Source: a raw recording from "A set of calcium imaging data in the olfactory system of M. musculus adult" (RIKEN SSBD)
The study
Two-photon GCaMP calcium imaging in living adult mice of olfactory sensory neurons and of mitral/tufted cell dendrites in the olfactory bulb, under controlled nasal airflow. Across the collection, airflow rate, odor, dilution, and periodic versus continuous airflow are varied; each movie is one trial.

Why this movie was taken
It is the blank (no odor, inferred from the file name) trial of a concentration series; another trial in the record is valeraldehyde 1:900. The mouse is tracheotomized, with artificial sniffing at one cycle per 0.6 s (inferred). Mitral/tufted cells (dendrites in glomeruli, inferred) express GCaMP3, brighter when calcium rises. Both panels show the same 509 x 24 µm strip, 0.66 µm per pixel before 3x enlargement. Top: gray fluorescence. Bottom: dF/F against the mean of 48-53 s, blurred by 4 µm; black no change, red +30%, yellow +80%, white +150% or more, blue -25%, cyan -50%. The 207 frames, each the mean of 3 scans, are 0.106 s apart and cover 48.0-69.8 s of a 73 s recording. Stimulus times are not recorded; odor onset at about 55 s is inferred from odor trials. There is no motion or bleaching correction, so movement and drift can also change the signal.

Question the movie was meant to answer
Without odor, does the calcium signal change during artificial sniffing, and if so, where, when and with what rhythm?

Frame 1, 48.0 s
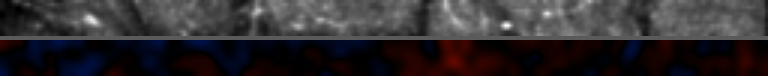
The strip crosses the glomerular layer of the olfactory bulb, where mitral and tufted cells expressing GCaMP3 spread their apical dendritic tufts. Finely textured territories roughly 50 to 100 µm wide, mostly parted by narrow dark gaps, are probably neighbouring glomeruli, with unlabelled periglomerular cells or vessels between them; the few bright spots may be thicker dendrites cut across.

In the mouse, each glomerulus gathers axons of sensory neurons sharing one odorant receptor. Their glutamate depolarizes the tufts, calcium enters through channels and receptors, and GCaMP3 brightens, while local interneurons restrain the response. Some sensory neurons also respond to airflow pressure itself, so sniffing clean air can drive certain glomeruli. With the trachea bypassing the nose, the experimenter sets nasal airflow, and this blank trial asks whether a 0.6 s rhythm reaches the dendrites without odor.

At 48.0 s the tufts are near their resting calcium. Most territories average within about 2% of baseline, but the narrow one just past the central dark gap is modestly raised, by about 6% on average and 12% at its strongest. That could be one phase of airflow-driven activity, spontaneous firing or slight tissue movement; a single frame cannot separate these, and this moment is itself part of the baseline.

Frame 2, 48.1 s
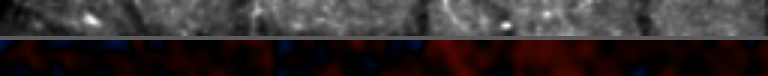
The tufts stay close to resting calcium, with a slight rise that is strongest in one glomerulus. The narrow territory just past the central dark gap keeps its 5% elevation, while the neuropil farther past the gap, in the next territory, goes from about 1% to 5% above baseline, reaching 9% in places. At the opposite end, slightly dim patches return to baseline.

If calcium is involved, weak synaptic drive may be reaching the dendrites of several glomeruli, most strongly those farther past the gap; GCaMP3 can brighten detectably within a tenth of a second. A change this small could also come from slight movement. One interval covers only about a sixth of the 0.6 s sniff cycle, so a rhythm would have to show as repeated rises in the same glomeruli.

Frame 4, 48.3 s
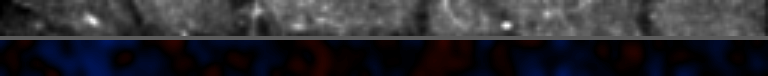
The tufts lose the slight rise, and much of the strip settles at or just below its baseline mean. Past the central dark gap, the neuropil farther along drops first, from about 5% above baseline to 1% within a tenth of a second, then slightly below. The dendrites beside the gap stay about 5% raised until 48.2 s and are only 1 to 2% so by 48.3 s. The territory at the far end dims last, to about 4% below, 6% at its bright spot.

If this is calcium, the tufts may be between inhalations, with sensory input pausing while pumps and buffers clear calcium; values below a baseline averaged over many sniffs would then be expected. The speed of the drop does not rule this out. In the odor trial of this series, calcium in these glomeruli, once driven by odor, rises and falls with each sniff over about 0.2 to 0.3 s, so GCaMP3 follows the cycle here. Slight movement remains possible. A sniff-locked signal should return in the same places near 48.7 s.

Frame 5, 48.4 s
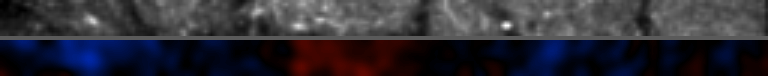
The glomeruli now divide by sign. The tufts just before the central dark gap go from baseline to about 5% above it, 10 to 12% in places, within a tenth of a second and fairly evenly across about 70 µm, while the far-end territory falls to about 7% below and the neuropil farther past the gap to 4% below. The dendrites just past the gap lose their weak residual elevation. A rise that stays within one territory is what shared input from one receptor type would produce, so airflow could be driving this glomerulus at its own phase of the sniff, as neighbours reach their low point.

The far-end bright spot fades with its surroundings, as expected if it belongs to the same labelled dendrites. Inhibition or a pause in input could lower them; a local focus shift is the alternative. The compact bright body between the two territories past the gap holds its brightness, which argues against a focus shift shared by the whole strip. Sniff locking would bring the rise back near 49.0 s.

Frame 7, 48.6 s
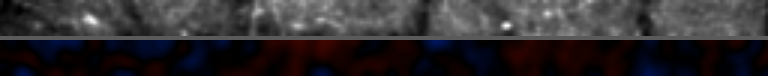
The glomerulus just before the central dark gap holds its modest rise for another tenth of a second, then partly loses it. At 48.5 s the elevation, still about 5% on average and 9% in places, reaches across nearly the whole territory and stops at the gap; by 48.6 s it is patchier and about 2%. That persistence and glomerular boundary fit a small calcium entry driven by shared input, with GCaMP3 dimming as calcium is cleared.

At the far end, the tufts and bright spot return to baseline within two frames. Such a quick recovery fits a new wave of excitatory input arriving with the next sniff at least as well as a focus shift.

Past the gap, the neuropil farther along goes from slightly below baseline to about 2% above. It was also raised at 48.1 s, so this is near the time expected for sniff locking, but one weak repeat is not yet a rhythm.

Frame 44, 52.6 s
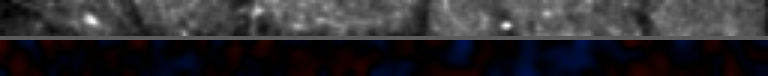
The glomeruli keep their resting calcium level over these four seconds, but each one fluctuates with the sniff. The far-end territory rises and falls by about 5% around its mean every 0.6 s and the neuropil farther past the gap by about 4%, reaching their highest levels together. The glomerulus before the central gap does the opposite, by about 1.5%, about half a cycle away. The largest far-end swing runs from 4% below baseline at 52.0 s to 8% above at 52.2 to 52.3 s, 12% at its bright spot, then back to baseline by 52.6 s.

Airflow-driven sensory input arriving at different phases would produce this pattern, because each glomerulus serves one receptor type. Rhythmic movement is the main alternative, but the fluctuation fills whole territories and its sign changes at their borders, while the tissue shifts sideways by only a few tenths of a micrometre and the compact bright body past the gap shows no comparable swing. The same pattern occurs before odor in the odor trial, so it belongs to these glomeruli rather than to one recording.

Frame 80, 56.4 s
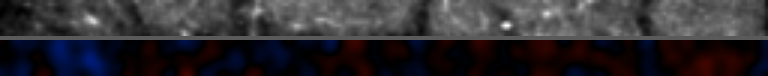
The far-end glomerulus responds at about the inferred stimulus time even though no odor was intended. Its tufts jump from baseline to about 14% above it within a tenth of a second at 55.2 s, hold 15% at 55.3 s, with nearly 30% around the bright spot, and are back by 55.5 to 55.6 s. They then sink below their earlier range, to about 8% under baseline near 56.3 s. No other territory shows a comparable jump, and the strip as a whole gains no sustained calcium.

The start coincides within about a tenth of a second with the odor response in the odor trial, so the switch of the air stream probably triggered it, through pressure, flow or a trace of odor in the line. A brief excitation followed by interneuron inhibition would give this order. A local shift of the tissue is possible, but the compact bright body past the gap holds steady.

The 0.6 s fluctuation continues throughout. The dendrites just past the gap show one of their larger cycles, about 8% and up to 19% locally at 55.9 s, falling to baseline as the far end dips and the glomerulus before the gap recovers slightly.

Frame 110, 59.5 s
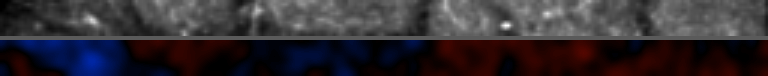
The far-end glomerulus has settled into a lower state, with a smaller sniff-locked fluctuation on top. Its tufts average about 7% below baseline from 56.4 to 59.5 s, and 11% below at the bright spot; near 59.2 s they reach 11% and 16% below, a little over 20% at the deepest point. The sniff fluctuation there is only about half its earlier size. The other glomeruli stay within 1 to 2% of baseline on average and keep their rhythm: the neuropil farther past the gap still swings by about 4% per cycle.

Reduced sensory input or interneuron inhibition could lower one glomerulus and weaken its rhythm together. The bright spot loses most, but the whole fan of labelled processes dims roughly in proportion to its brightness, as a shared fall in GCaMP3 signal would. Slow focus drift would be expected to reach neighbouring territories too, although a local shift cannot be excluded. Because the low state follows the pulse at the inferred stimulus time, it is probably tied to that switch.

Past the gap, two neighbouring territories rise by about 5% at 58.9 to 59.0 s and 3 to 4% at 59.4 to 59.5 s, one sniff later.

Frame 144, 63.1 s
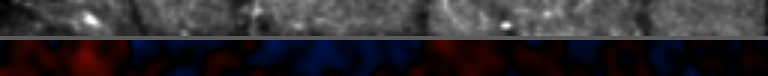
The far-end glomerulus stays low until about 61.1 s, then recovers within a second and regains its full sniff rhythm. Its tufts are about 10% below baseline at 61.0 s, reach baseline at 61.8 s, and from 62.4 to 63.1 s swing between 7% above, 11% at the bright spot, and 4% below at 62.8 s. The pulse and low state together lasted about six seconds from 55.2 s.

A low state with such a clear start and end looks like the footprint of a timed stimulus rather than wandering focus. In the odor trial the same bright structure is also reduced, more weakly, from about 55.5 s, and also recovers near 61.2 s, while its neighbours respond strongly. Lateral or local inhibition, or less excitatory drive from changed airflow, could do this; the blank shows that it does not need the intended odor.

The fast rhythm persists. The dip at 62.8 s comes six sniff periods after the 59.2 s minimum, together with a fall of about 7% farther past the gap, while the glomerulus before the gap is closer to baseline than on either side of the dip. The fall and recovery take about 0.3 s each, as sniff-driven GCaMP3 signals do in the odor trial.

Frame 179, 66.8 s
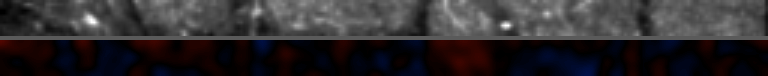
The tufts still show no lasting calcium response, and the sniff rhythm continues at full size. The far-end territory swings from about 5% below baseline at 66.4 s, 9% at its bright spot, to 5% and 9% above at 66.6 to 66.7 s. The neuropil farther past the gap rises by about 8% at 66.1 s and 5% at 66.6 s, 0.5 s apart but in step with a 0.6 s cycle when sampled every tenth of a second; over these four seconds its period, like that of the far end, is 0.60 s. The far-end dip at 66.4 s comes six sniff periods after the one at 62.8 s.

Fine dendritic branches stand out more in the glomerulus before the central gap when the far-end spot dims. That glomerulus is brightening then, by about 2%, and labelled branches should gain contrast as their GCaMP3 brightens over the diffuse background, as they do in the odor trial. The change therefore does not by itself show tissue tilting through focus.

The territory next to the far end also dips on its own, by about 3 to 5% from 63.2 to 64.6 s, a slower change that could be reduced input or slight local movement.

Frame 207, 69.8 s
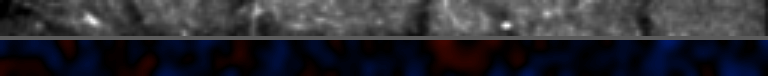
The tufts reach the end of the trial without a lasting calcium response, still repeating the sniff-locked, spatially opposed fluctuation seen since the start. At 69.4 s the far-end territory drops about 7%, 10% at its bright spot, and the neuropil farther past the central gap dips about 4%, while the glomerulus before the gap rises 5%. Within another 0.2 s the far-end tufts are slightly above baseline and that glomerulus is back at it.

The opposition has kept the same phase through the whole recording: each glomerulus peaks at its own moment of the 0.6 s cycle, with the one before the gap about half a cycle from the far end. The 3.0 s since the 66.4 s dip is five sniff periods. Such strict timing fits the artificial sniff rather than free breathing through the trachea. In the odor trial, odor-driven calcium in the glomerulus before the gap peaks at the same phase as its small rhythm before odor, so airflow-driven calcium is the likelier reading, although pump-driven movement could add to it.

The territory next to the far end has one larger cycle, 7% at 69.1 s. Dendrites just past the gap average about 2% raised, from slow drift or weak tonic activity.

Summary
Mitral and tufted cells spread GCaMP3-filled tufts in glomeruli, where sensory axons release glutamate and calcium entry brightens the reporter. Airflow alone can excite some sensory neurons: in other work about half of glomeruli showed airflow-driven responses in sensory axons (reviewed in PMC13116878), and in freely breathing anesthetized mice sensory axon terminals and many tufted cells follow inhalation without added odor (PMC7378796).

Throughout this blank, the glomeruli fluctuate every 0.6 s: by about 4 to 5% in the far-end territory and farther past the central gap, and by 1 to 2% elsewhere. The glomerulus before the gap runs about half a cycle out of step. The rhythm never lapses; only its size varies.

One slower event stands out. At 55.2 s, close to the inferred stimulus time, the far-end territory jumps about 15% (up to 30% locally) for 0.3 s, then sinks to about 7% below baseline, and recovers from 61.2 s. Its sniff fluctuation is about half size while it is low.

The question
Yes, fluorescence changes without odor, with the 0.6 s rhythm of the artificial sniff, before, during and after the inferred stimulus window. Its period holds over all 36 cycles as sharply as this recording can resolve, which argues against spontaneous breathing. It is strongest in the far-end territory and farther past the gap, weaker in the others, and opposed before the gap. No territory shows a lasting calcium rise.

Calcium is the likelier source, though not proven. The rhythm fills whole territories and changes sign at their borders. Sideways shifts are only a few tenths of a micrometre, and a compact bright body past the gap stays nearly steady while tissue around it fluctuates. The same map appears before odor in the odor trial, where odor-driven calcium before the gap peaks at the same phase. Those odor-driven cycles also rise and fall in 0.2 to 0.3 s, so the speed seen here does not require movement. Pump-driven movement may still contribute, mainly at the far end, where no steady landmark lies nearby.

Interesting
1. The far-end pulse and low state last about six seconds, and in the odor trial the same structure is also lower from about 55.5 to 61.2 s, without the pulse. The stimulus switch probably triggers it, through flow, pressure or trace odor, followed by inhibition or reduced drive (moderate confidence for the timing, low for the cause). Repeat blanks with logged valve times, sham switches and a calcium-independent red marker.

2. The opposed phases could mean that airflow reaches, or excites, different receptor types at different times, or that inhibition delays some glomeruli (moderate confidence). Change the sniff period or stop the airflow while logging pump and breathing; phases carried by sensory input should vanish when that input is blocked, and movement should not.

3. Some glomeruli also wander slowly and separately: the territory next to the far end dips 3 to 5% from 63.2 to 64.6 s and peaks 7% at 69.1 s, and the dendrites just past the gap are often 2 to 8% raised. This may be spontaneous activity or small local movement (low confidence). Motion-corrected recordings with local glutamate-receptor blockade would separate them.

